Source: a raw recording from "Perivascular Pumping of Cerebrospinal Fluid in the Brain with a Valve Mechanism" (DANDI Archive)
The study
The authors image penetrating branches of the middle cerebral artery in living mice by two-photon microscopy, at 0 and 100 µm depth, and ask how arterial wall motion could move cerebrospinal fluid along the spaces around these vessels. Whisker air puffs are used to study functional hyperemia, the blood-flow response to neural activity.

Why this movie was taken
It is one of many recordings in the collection, not picked for what it shows, and may be uneventful. Male C57BL/6JRj mouse 311, 80 days old, recording 2, at 100 µm (depth from the session name; the stock description says 0 µm). FITC dye in the blood (910 nm excitation) makes vessel lumens bright, so their width reports diameter; the vessel wall and surrounding fluid are not labelled. One grayscale panel: the round profile near the centre is the artery in cross-section, with other vessels around it. Baseline 0 to 30 s, air puffs 30 to 60 s, no stimulus 60 to 89 s (protocol timing). Each of the 178 frames averages 57 raw frames (0.5 s), so heartbeat pulsation is not resolved. Contrast is fixed; motion and bleaching are uncorrected; comb-like edges are a scan artefact. Scale not recorded; the picture may be rotated or mirrored.

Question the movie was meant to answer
Does the diameter of the artery at this depth change around whisker stimulation, and if so, when and how?

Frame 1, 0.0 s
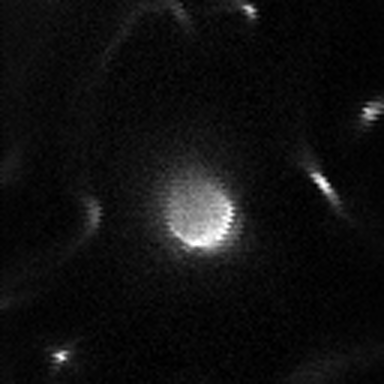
A penetrating arteriole, a branch of the middle cerebral artery, carries blood down into the cortex and is cut here in cross-section, with its FITC-filled plasma making the lumen a bright, nearly round disc. Smaller vessels, probably mostly capillaries, appear around it as short streaks and spots where they cross the plane. The unlabelled dark surround holds the arteriole's endothelium, its ring of smooth muscle, any perivascular fluid space, and the astrocytes and neurons beyond.

Smooth muscle tone sets the lumen's width. In other work, active neurons and their neighbours release signals that relax this muscle, so the arteriole widens and local flow rises; tone also drifts slowly without stimulation. Either movement could displace fluid around the vessel. The air puffs at 30 s will test whether whisker input drives such a change at this depth.

Now, in unstimulated baseline, the arteriole is open and perfused. Its dimmer core and brighter crescent along one side fit red cells, which exclude the dye, travelling centrally with plasma near the wall, though the one-sidedness and the diffuse opposite edge probably also reflect a tilted vessel. One frame gives a starting diameter but cannot show how constricted the muscle is.

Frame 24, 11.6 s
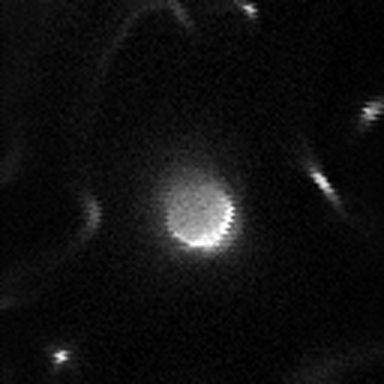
The arteriole settles to a nearly steady calibre through this stretch of unstimulated baseline. Its lumen reads about 1.5 to 2% narrower in the first seconds than from about 5 s on, then holds within about half a percent to 11.6 s. The smooth muscle is therefore probably keeping a roughly constant tone, with constriction and relaxation in balance. The tiny early rise could be a slight relaxation, but the neighbouring capillary also shifts and dims slightly over the same seconds, so the tissue settling into the imaging plane explains it at least as well. Any slow spontaneous oscillation is either too small to see here or slower than these 12 s, and heartbeat pulsation is averaged out.

The bright crescent stays on the same side throughout, which favours a fixed cause such as vessel tilt, or a lasting asymmetry in the flowing red-cell column, over passing clusters of cells. This steadiness gives a usable reference for the air puffs.

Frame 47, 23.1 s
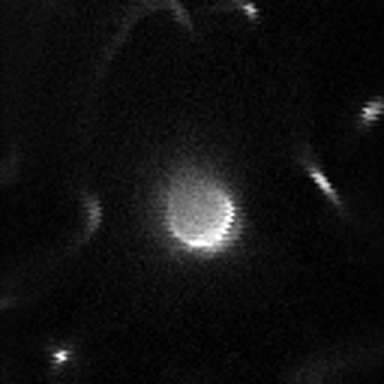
The arteriole is still holding its calibre late in the unstimulated baseline, so its smooth muscle has probably neither relaxed nor tightened appreciably. The crescent-bordered wall and the opposite side of the lumen keep nearly the same separation throughout. In other work, cortical arterioles often show spontaneous vasomotion near 0.1 Hz. About two such cycles would fit into these 23 s, so any rhythm of that kind here is too small to see by eye; a much slower drift remains possible.

The faint glow outside the crescent and the lumen's diffuse far edge both spread a little toward the end, while the faint looping vessel nearby becomes slightly clearer. With the bright rim itself staying put, a slight depth shift across a tilted vessel fits better than dilation, or than dye leaking into the perivascular space. The sharp rim is therefore the safer guide to diameter once the puffs begin.

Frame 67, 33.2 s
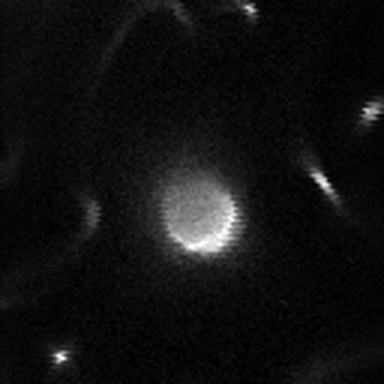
The arteriole has begun to dilate, probably because its smooth muscle is relaxing. Its calibre stays at the baseline value to 32.2 s, edges up by about 1% at 32.7 s, and by 33.2 s the crescent-bordered wall and the opposite side have moved apart, widening the lumen by about 5%. By protocol timing, the visible onset therefore falls about 2.5 to 3 s after stimulation began.

That delay suits functional hyperemia: in other work, whisker-driven neurons and neighbouring cells release signals that relax arteriolar muscle within seconds, although the share of nitric oxide in starting the response is disputed (PMC12180670). A startle or arousal response could also contribute, and one trial cannot separate them.

Sideways drift cannot explain the widening, because the faint loop on one side and the capillary on the other both shift slightly away from the arteriole, in opposite directions. That suggests the expanding wall is already pushing the tissue around it and probably squeezing the unlabelled perivascular space, but fluid movement is not visible here.

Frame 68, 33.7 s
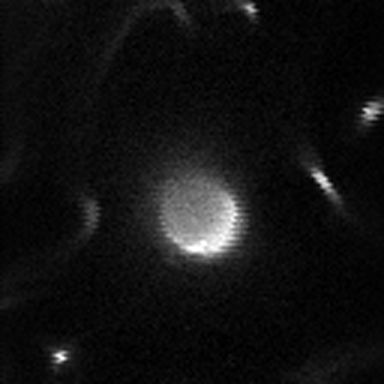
The arteriole is still dilating fast, probably because its smooth muscle continues to relax while the puffs go on. In half a second the lumen gains about another 3%, reaching about 8% above baseline, and the crescent-bordered wall and the wall opposite both move outward. This step is several times the frame-to-frame flicker of about half a percent, so it is a real continuation of the widening seen at 33.2 s rather than a brief jump.

Outward movement on opposite sides suggests relaxation around the whole muscle ring rather than sideways displacement of the vessel. The faint loop and the capillary on the other side are both carried slightly farther from the arteriole, as a swelling vessel pressing on soft tissue would do. Because flow resistance falls steeply with radius, even this modest widening would ease blood delivery considerably if driving pressure held, although flow itself is not measured here. The peak cannot yet be placed.

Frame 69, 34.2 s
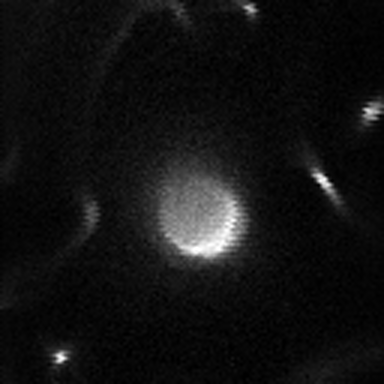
The arteriole is still dilating about 4 s into the puffs, but more slowly, so the relaxation of its smooth muscle is probably nearing its limit for now. The lumen gains about 1.5% in this half-second, against about 3% in the step before, and stands close to a tenth wider than at baseline. The faint loop is pushed a little farther out, which agrees with a slowing expansion.

The bright crescent itself is now thicker and smoother, extending inward as well as outward. The inward part probably reflects a changed distribution of dye-excluding red cells and plasma near the wall, or a slightly different depth through the tilted vessel, and should not be counted as dilation. What the frames support is a rapid response completed largely within about two seconds of becoming visible, without yet showing a plateau or peak.

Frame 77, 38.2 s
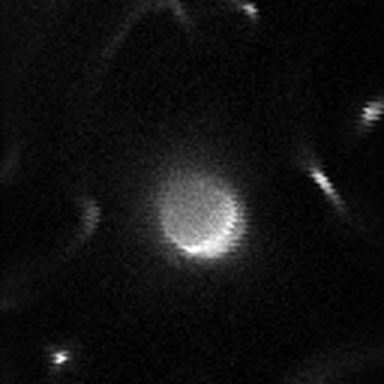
The arteriole now holds its dilated calibre, so the early widening has levelled off into a plateau while the puffs continue. From 34.2 to 38.2 s the crescent-bordered wall and the wall facing the faint loop stay at nearly the same separation, with only flicker-sized differences. Most of the visible dilation was therefore complete by about 4 s after stimulation began, and 34.2 s now looks like the start of the plateau rather than a pause.

The smooth muscle has probably settled at a lower tone, with relaxing signals balanced against its tendency to constrict. A steady wall would also displace little further perivascular fluid by this slow route, although fluid and heartbeat pulsation are not visible here.

The lumen's diffuse edge reaches slightly farther and the crescent's bright part is redistributed, but the sharp rim does not follow, so a small depth shift or altered red-cell distribution is likelier than more dilation.

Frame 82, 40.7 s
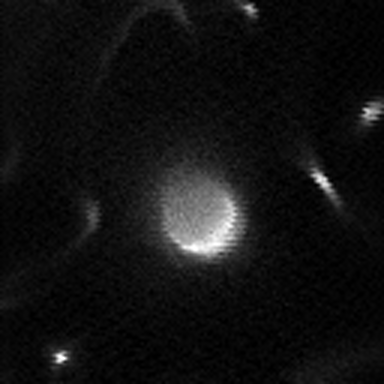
The arteriole has begun to regain tone while the puffs are still running. Its calibre holds the plateau until about 39.2 s and then narrows in successive frames, from about 9% to about 6% above baseline by 40.7 s, a loss well beyond frame-to-frame flicker. The faint loop moves back toward the vessel over the same seconds, while the capillary on the other side also eases inward, so the wall is really retreating and sideways drift does not explain it. The lumen stays wider than at baseline, so this is a partial reversal.

The smooth muscle is probably contracting against a weakening relaxing drive, as adapting neuronal activity could produce; the fading of an initial startle or a slow spontaneous oscillation could look the same. In other work on awake mice, 30 s of whisker puffs instead gave an early peak followed by further slow widening (PMC9780254), so a sag this early is not simply what sustained stimulation always does. The plateau has ended while stimulation continues.

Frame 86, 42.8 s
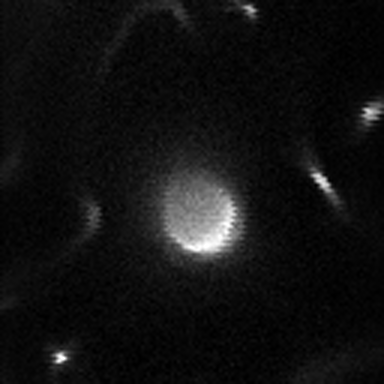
The arteriole is regaining tone steadily about 11 to 13 s into the puffs. Its calibre falls from about 6% to about 4% above baseline between 40.7 and 42.8 s, so more than half of the early dilation has now been lost although stimulation is due to continue. The gradual narrowing seen by 40.7 s is therefore a real sag rather than flicker.

The crescent-bordered wall, the wall facing the faint loop and the diffuse edge all draw in, which fits contraction around the whole muscle ring. The loop follows the retreating wall back toward the arteriole, recovering about two thirds of its earlier displacement, so the surrounding tissue is relaxing inward as well.

The smooth muscle is probably contracting against a weaker relaxing drive, as neuronal adaptation or a fading startle might produce; spontaneous vasomotion remains possible. The inward movement would let the perivascular space reopen, but its fluid remains unseen.

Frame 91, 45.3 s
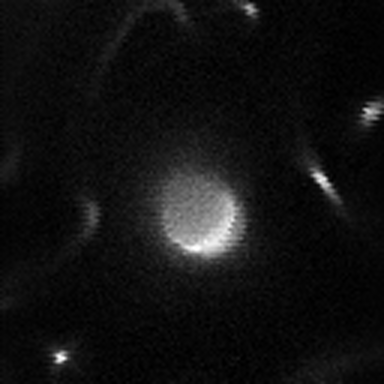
The arteriole dilates a second time about 14 to 15 s into the puffs, so its smooth muscle has relaxed again. The sag reaches its lowest point at about 43.3 to 43.8 s, roughly 4% above baseline. Then, from 44.3 s, the wall facing the loop and the crescent-bordered side move apart and the lumen reaches about 8% above baseline by 45.3 s. This rise takes little more than a second, as fast as relaxation at puff onset but smaller, and it is far larger than flicker, so it is a distinct second response rather than a fluctuation around a plateau.

The faint loop is pushed outward again as the wall expands, which argues for real widening. The crescent becomes dimmer and more diffuse, so a small depth shift through the tilted vessel may add to the outer glow.

A renewed burst of whisker-driven activity, a pattern in the puffs themselves, a bout of movement or arousal, or vasomotion could each cause such a step. The puff pattern and behaviour are not recorded here, so they cannot be told apart.

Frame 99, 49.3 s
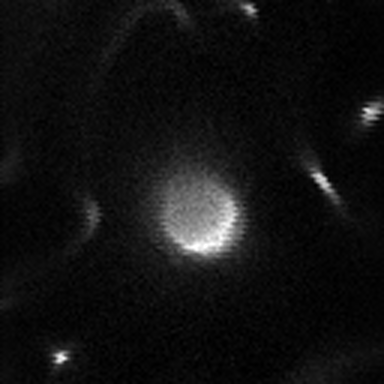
The arteriole holds its second dilation for about 2 s and then slowly narrows, so its smooth muscle is again regaining tone while the puffs should still be running. From 45.3 to about 47.3 s the lumen stays about 7 to 8% wider than at baseline; by 49.3 s it has fallen to about 5%. The wall facing the loop and the crescent-bordered wall both draw in, and the faint loop drifts back toward the vessel with them.

The glow outside the lower crescent, which had strengthened by 45.3 s, fades again as the rim draws inward. That fits constriction, although a small depth shift across the tilted vessel may contribute.

The shape repeats the first response: a rise of a second or two, then a slower fall. Muscle relaxation therefore seems to come in separate surges on top of a raised calibre, rather than as one level plateau. Because the fall begins well before 60 s, stimulus offset cannot be its cause.

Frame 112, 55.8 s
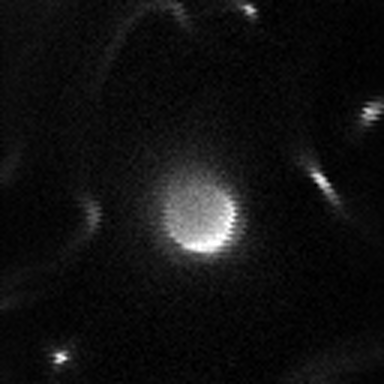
The arteriole keeps regaining tone through the later part of the puffs. From 49.3 to about 53.8 s its calibre declines gradually from about 5% to about 3% above baseline, and it then stays near 2 to 3% to 55.8 s. The wall facing the loop lies slightly inward and the lower crescent-bordered wall has drawn up, while the faint loop stays near its position, a little outside where it sat at baseline.

The loss since 49.3 s is only about 3%, but it accumulates in one direction and continues the narrowing that began after about 47 s, so it is a slow constriction rather than flicker. The smooth muscle is probably contracting against a weakening relaxing drive, as neuronal adaptation could produce, though a slow spontaneous fluctuation would look similar.

Although stimulation is due to last until 60 s, the arteriole is now closer to its baseline calibre than to its early peak. Because the decline precedes 60 s, stimulus offset cannot be its cause.

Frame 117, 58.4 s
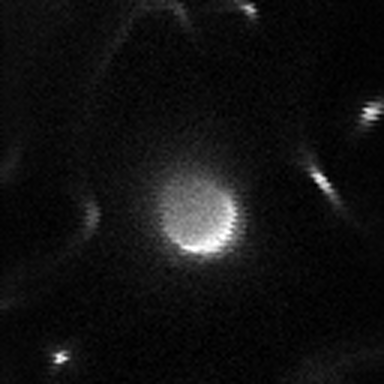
The arteriole begins a third dilation at the end of this stretch, so its smooth muscle is relaxing again while the puffs should still be running. Its calibre stays about 3% above baseline until 57.3 s, hardly rises at 57.8 s, and reaches about 5% by 58.4 s. The wall facing the loop and the crescent-bordered wall both move outward.

The faint loop shifts away from the arteriole at the same moment, as it did during the two earlier dilations. That makes expansion of the vessel a better explanation than sideways tissue drift, although a small depth shift through the tilted arteriole may contribute.

The speed of the step recalls puff onset more than the slow changes of the preceding ten seconds. A fresh surge of whisker-driven activity or a bout of arousal or movement would fit; a slow recovery from adaptation would not be expected to start so abruptly. Since the scheduled offset has not come, it is not a response to the puffs ending.

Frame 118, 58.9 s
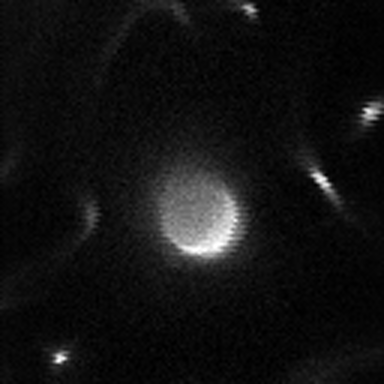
The arteriole is dilating rapidly about a second before the puffs are due to end, so its smooth muscle is still relaxing. In half a second the lumen widens by about another 3%, from about 5% to about 8% above baseline. The lower crescent-bordered wall, the side wall facing the loop and the diffuse edge all move outward, which fits relaxation around the whole ring. This step is several times the usual flicker and about as fast as the widening at puff onset.

The faint loop is carried clearly farther from the vessel, its largest single step since the puffs began except for the first response. The neighbouring capillary on the other side begins to edge outward too, so the tissue is being pushed apart rather than sliding one way. Some of the apparent enlargement may still come from a small depth shift, because the crescent also thickens inward. The arteriole is widening again, not returning to baseline.

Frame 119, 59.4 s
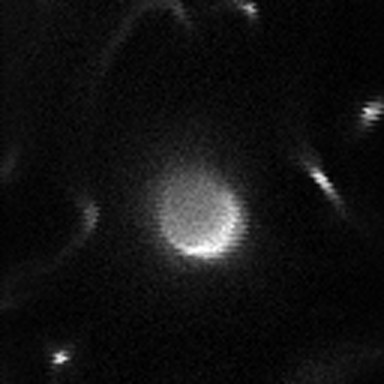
The arteriole continues its late dilation into the last half-second before the puffs are due to end, so its smooth muscle is still relaxing. The lumen widens by roughly another 2 to 3%, to about 10 to 11% above baseline, which equals or slightly exceeds its calibre just after puff onset. In about a second and a half it has regained everything lost during the slow narrowing of the preceding ten seconds.

The crescent itself becomes dimmer and less sharply bordered along its side, as it did during the first dilation; a changed distribution of red cells and plasma near the wall, or a small depth shift through the tilted arteriole, could soften it. The faint loop stays at its outermost position, consistent with an enlarged vessel pressing on the tissue.

The muscle clearly still responds strongly after almost 30 s of stimulation, so the earlier sag did not reflect exhaustion of the vasodilator response. Any narrowing after 60 s would start from this widened state.

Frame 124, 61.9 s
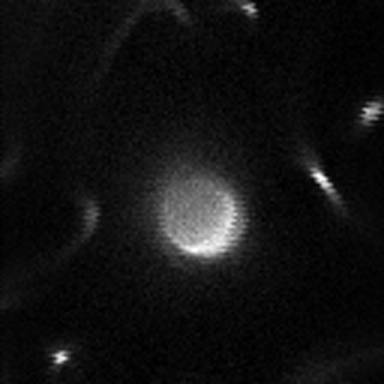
The arteriole reaches its widest calibre around the scheduled end of the puffs and then begins to narrow. The lumen peaks at about 11% above baseline between 59.9 and 60.4 s, is hardly changed at 60.9 s, and has lost 1 to 2% by 61.4 to 61.9 s. Its smooth muscle has therefore probably started to regain tone about 1 to 1.5 s after stimulation was due to stop, though the step is still small.

Some lag is expected, because vasodilator signals and the muscle's relaxed state can outlast the neuronal activity. This peak, however, belongs to a rise that began about 2 s before the scheduled offset, so the narrowing may be the decay of that separate surge as much as a response to the puffs ending.

The faint loop reaches its outermost position with the widest lumen and starts back with it. At 61.9 s the brightest part of the crescent's side sits farther inward, with a dimmer glow in its former border, as a retreating wall or a slight depth shift would give.

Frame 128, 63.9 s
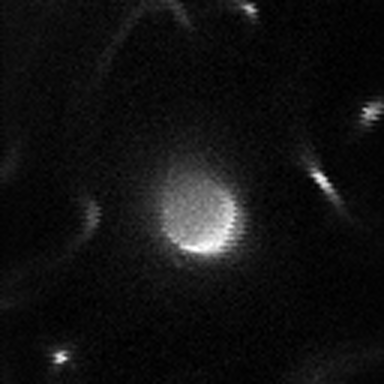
The arteriole is regaining tone 3 to 4 s after the scheduled end of the puffs. Its calibre falls from about 9% to about 6 to 7% above baseline between 61.9 and 62.9 s and then eases more slowly to 63.9 s. The lower crescent-bordered wall and the wall facing the loop both draw inward, and the loss is several times the flicker, so the narrowing hinted at by 61.9 s is now established.

The smooth muscle is probably contracting as vasodilator signals fade, which in other work takes several seconds. The faint loop moves back toward the arteriole with the wall, and the capillary on the far side eases inward too, which argues against a sideways drift. A small depth shift through the tilted vessel may still affect the haze at the diffuse edge.

The lumen remains well above baseline. Its narrowing so far is slower than the dilation, which gained about a tenth in less than 2 s at puff onset.

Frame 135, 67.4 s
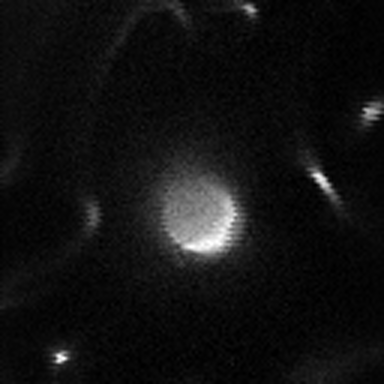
The arteriole continues to regain tone about 7 s after the scheduled end of the puffs. Its calibre eases down from about 6 to 7% to about 4 to 5% above baseline, with a brief pause near 65 s. By 67.4 s it has therefore lost more than half of the dilation present when stimulation was due to stop. The narrowing established by 63.9 s has progressed, though each half-second step is close to flicker.

The diffuse edge and the sharp rim both draw in, as contraction around the muscle ring requires, and the faint loop follows the wall most of the way back to its baseline position. By 67.4 s the crescent has also thickened inward, which may reflect a changed red-cell distribution or a slight depth shift.

The gradual fall suggests that vasodilator signals are clearing, or that the muscle's contraction recovers, over several seconds. A fading arousal response could give the same time course.

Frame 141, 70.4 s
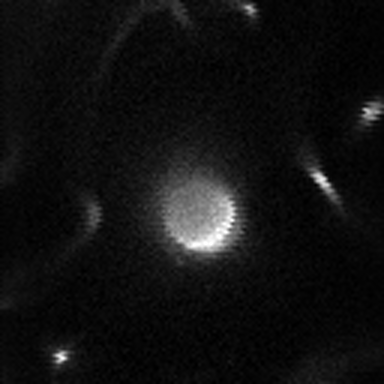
The arteriole keeps narrowing about 10 s after the scheduled end of the puffs and is now only about 3% wider than at baseline. Its smooth muscle has therefore regained most of its resting tone: roughly three quarters of the dilation present at 60 s is gone. From 67.4 to 70.4 s the lumen loses another 1 to 2%, gradually, with the lower crescent-bordered wall drawing up and the wall facing the loop moving inward.

The faint loop has returned almost to its baseline position, so the tissue beside the vessel has followed the retreating wall. The crescent becomes thinner while a weaker glow persists outside it, which fits a smaller lumen with a slight depth shift or a changed red-cell distribution.

Recovery is clearly slower than onset: the vessel gained about a tenth in under 2 s but has needed about 10 s to lose most of it. Lingering vasodilator signals, slow recovery of contraction or fading arousal could each set this pace.

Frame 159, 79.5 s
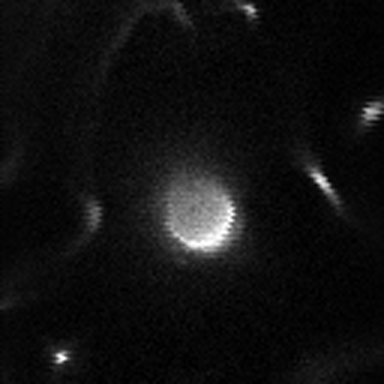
The arteriole completes its return to resting tone between about 10 and 20 s after the scheduled end of the puffs. Its calibre eases from about 3% above baseline to about 2% by 74 s and about 1% by 77 s, and by 79.5 s it cannot be told apart from its calibre before the puffs. No single step exceeds flicker, but the small changes accumulate in one direction, without the rapid re-dilations seen during stimulation.

The smooth muscle is probably completing its contraction as the last vasodilator signals or arousal fade, although a slow spontaneous drift could look the same. The wall facing the loop and the lower wall creep inward, and the faint loop is back at, or just inside, its baseline position. The neighbouring capillary keeps its place, arguing against sideways drift.

So gradual a retreat would let perivascular fluid refill the space gently, but that fluid remains unseen.

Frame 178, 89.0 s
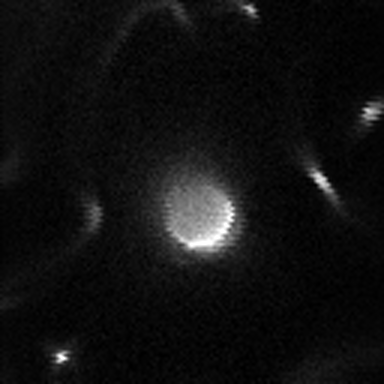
The arteriole holds its baseline calibre through the last 10 s, within about 1%, so its smooth muscle has settled back at its resting tone by 20 s after the scheduled end of the puffs and stays there to 29 s. There is no undershoot beyond flicker and no new dilation. The lower crescent is again thin and sharp, as before stimulation, and the faint loop lies at or just inside its starting position.

Across the recording, the arteriole dilated by about a tenth within about 4 s of puff onset, sagged to about 4% above baseline, dilated again to about 8% near 45 s, sagged to about 3%, dilated a third time to about 11% around 60 s, and then returned to baseline over 15 to 20 s. The onset fits functional hyperemia. The repeated surges suggest that relaxing drive came in bursts, from the puffs, arousal, movement or vasomotion, which one trial cannot separate. Any resulting perivascular fluid movement remains inferred.

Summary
A penetrating arteriole sets local blood supply through smooth muscle tone, with FITC-filled plasma reporting lumen width. Apart from a 1.5 to 2% settling in the first seconds, it held its calibre within about 1% through baseline and the first 2 s of the puffs. It then widened by about 10% between about 32.5 and 34.2 s and stayed there until about 39 s. The dilation was not level after that. It sagged to about 4% above baseline by 43.8 s, jumped back to about 8% by 45.3 s, sagged to about 3% by 56 s, and rose again from about 57.8 s to its widest, about 11%, at 59.9 to 60.4 s.

From about 61 s it narrowed without another surge. Half of that dilation was gone by about 66 s and three quarters by 70 s, and the lumen was back at baseline by about 77 to 80 s. Repeated bursts of muscle relaxation, each followed by slower recovery of tone, explain this best. Perivascular fluid was never visible.

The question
Yes: the arteriole dilates from about 2.5 to 3 s after puff onset, in three surges peaking near 35, 45 and 60 s, and returns to baseline 17 to 20 s after the scheduled offset. The last surge starts about 2 s before that offset, so it is not a response to the puffs ending. Opposite walls move apart each time, far beyond the half-percent flicker, supporting real widening rather than drift. The sizes depend on where the blurred edge is placed: half-maximum edges give about 10%, and a fixed brightness level about 13 to 15% at the peaks.

The timing of the first surge fits functional hyperemia. A second recording of this mouse at the same depth shows an early dilation, a sag and another rise close to 60 s, while a recording from another mouse shows little or no puff response. In other work on awake mice, 30 s of whisker puffs gave an early peak and then a progressive late increase (PMC9780254); the abrupt surges here match only partly. The puff pattern, arousal, movement or vasomotion could produce them. Puff timestamps, repeated and unpuffed trials, and pupil or locomotion records would separate these.

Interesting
The faint capillary loop beside the arteriole moves away from it in all three dilations and back in each sag, tracking calibre closely, while the capillary on the other side moves a smaller distance the opposite way. The widening vessel probably pushes tissue as well as squeezing perivascular fluid, as seen in awake mice where tissue moved outward by 20 to 80% of the wall's movement (PMC7441569). Confidence is moderate, because a depth shift could exaggerate the loop's movement; labelled tissue and volumetric imaging would test this.

The bright crescent is broader and less sharp while the vessel is dilated, then nearly as thin and crisp again by 89.0 s. The plasma layer or red-cell distribution may change with calibre. Confidence is low, since wall tilt, a slight depth shift or pulsation blurred by averaging could do the same; labelled red cells and unaveraged frames would distinguish them.

Each surge rises in about 1 to 2 s but decays over many seconds, with a time constant of roughly 9 s after the last. Such asymmetry could drive perivascular fluid faster outward than back. I am fairly sure of the timing in this trial, not its cause; repeated trials with fluid tracers and wall-calcium imaging would test it.

